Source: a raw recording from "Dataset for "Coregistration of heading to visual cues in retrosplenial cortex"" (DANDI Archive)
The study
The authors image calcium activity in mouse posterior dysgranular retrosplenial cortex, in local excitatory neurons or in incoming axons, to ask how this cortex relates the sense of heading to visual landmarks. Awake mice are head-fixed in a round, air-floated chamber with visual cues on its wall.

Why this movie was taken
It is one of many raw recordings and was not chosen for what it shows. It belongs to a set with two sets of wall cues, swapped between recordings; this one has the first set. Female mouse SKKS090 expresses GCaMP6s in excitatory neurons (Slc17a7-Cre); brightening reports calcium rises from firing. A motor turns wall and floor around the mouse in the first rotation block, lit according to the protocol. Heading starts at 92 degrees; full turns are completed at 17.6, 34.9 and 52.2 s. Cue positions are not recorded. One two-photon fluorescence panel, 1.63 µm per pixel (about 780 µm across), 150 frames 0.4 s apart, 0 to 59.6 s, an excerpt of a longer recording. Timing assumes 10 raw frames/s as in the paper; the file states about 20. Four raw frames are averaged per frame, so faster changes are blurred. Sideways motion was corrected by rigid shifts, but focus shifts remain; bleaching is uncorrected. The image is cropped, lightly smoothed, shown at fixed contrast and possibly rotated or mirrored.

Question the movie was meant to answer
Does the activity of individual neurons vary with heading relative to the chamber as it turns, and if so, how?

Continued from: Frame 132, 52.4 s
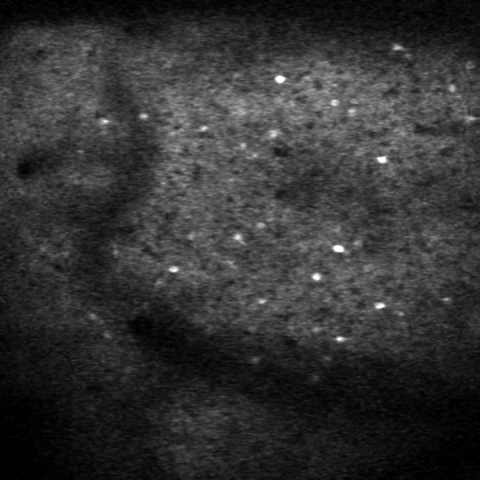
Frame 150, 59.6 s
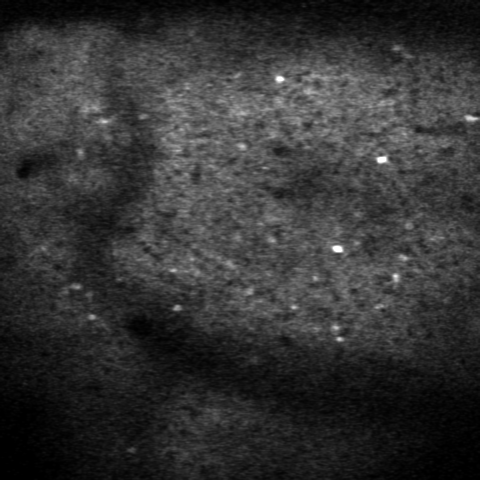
Many of the recently active excitatory neurons wind down as the chamber turns about 149 degrees into its fourth turn. The upper pair goes first, nearly lost by about 56 s, while the central soma with a short process fades gradually. From about 56 s the trio's lowest member, a soma below and right of it, and one near the lower vessel shadow fade too. The trio's right-hand member, the strong newcomer of 52.0 s, instead stays bright to the end, some 170 degrees, as do the upper member of the stacked pair and an upper central soma. Unequal timing suggests separate slowing of firing and calcium clearance more than lost focus. A few weaker somata emerge from 57.2 s, including two near the shadow. The elongated right-edge cell disappears at 57.2 s and returns, so some focus change remains possible.

Headings that accompanied the broad recruitment at 7.6 s now recur a third time without a comparable group, further weakening a heading-locked cause for it. One member of that recruitment does return: the ring-shaped soma, dark until 57.2 s, lights from about 58 s and is bright at 59.2 s, near heading 238. It has now fired at nearly the same heading on all four passes, which chance explains poorly. Most cells still show shifting, often prolonged activity without repeated tuning.

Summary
Firing opens calcium channels in retrosplenial excitatory neurons, and GCaMP6s brightens the soma, then fades over a second or more after spiking slows. With the head fixed, any heading signal must come mainly from visual cues, with possible contributions from floor motion, locomotion and arousal.

Throughout, a sparse, changing set of neurons was active while the neuropil stayed fairly even. A larger group joined by 7.6 s, then dispersed. By 27.6 s activity had narrowed largely to a lower central trio. New cells fired through the third turn, and many had wound down by 59.6 s. The two neighbouring somata bright from the start were weak at 27.6 s and dark at 42.4 s, and one was bright again at 59.6 s, so they are more likely active than unhealthy. Amid this slow turnover one fainter, ring-shaped soma fired briefly once per turn.

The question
Yes for at least one neuron, but not visibly for most. The ring-shaped soma, about 50 µm from the process-bearing cell, peaks at 6.8, 24.4, 42.0 and about 59.2 s, at headings near 232, 236, 242 and 238 degrees. Each response spans roughly 40 to 60 degrees and the cell is nearly silent over most other headings, apart from a weaker bump near 27 s. Over the first three turns, only about 0.14% of random shifts of its turns align as well. Among 160 cells tested, roughly 0.2 would do so by chance, and the fourth turn was an independent repeat. Indicator lag puts its spiking some 10 degrees or more earlier. This fits a landmark-linked heading response, but cue positions are unknown, and any event locked to chamber angle, such as a floor feature or motor sound, could drive it.

Across the 160 cells, 5 passed a 5% test where 8 are expected by chance, and the activity pattern is no more alike one turn apart than at other delays. The method found all 40 simulated tuned cells. Strong, reliable tuning is therefore rare in this excerpt; weak tuning, or tuning hidden where the display clips the brightest cells, needs more turns. Other work finds retrosplenial head-direction signals that follow the anterior thalamus and a rotating visual cue (PMC10932540), so a tuned cell here is plausible.

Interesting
1. Some neurons stay bright for many seconds, including the trio's left-hand and lowest members around 27.6 s, longer than one GCaMP6s decay. This could reflect sustained firing or slow changes in arousal. I am fairly sure of the duration, not the cause; clipping hides smaller changes. Targeted electrical recording with pupil and running measurements would test it.

2. Two right-hand neurons about 34 µm apart take turns: one is active from about 17 to 31 s and again from 51 s, the other mainly from 36 to 51 s. The first was also bright at 0 s, so it was active near heading 90 on three of four passes, but it missed the second return. Separate inputs, local inhibition or chance could explain the swap; their opposition is not exceptional among these slow cells. I am sure they are distinct and unsure of any interaction. Pairwise correlations over a longer recording, then stimulating one cell, would test it.

3. The recruitment by 7.6 s had no comparable group at that heading later, although the ring-shaped cell within it returned each time. One neuron may have followed heading while most of the others joined for another reason, such as movement, arousal or novelty; this is a guess. Aligning such events to behaviour across recordings would test it.

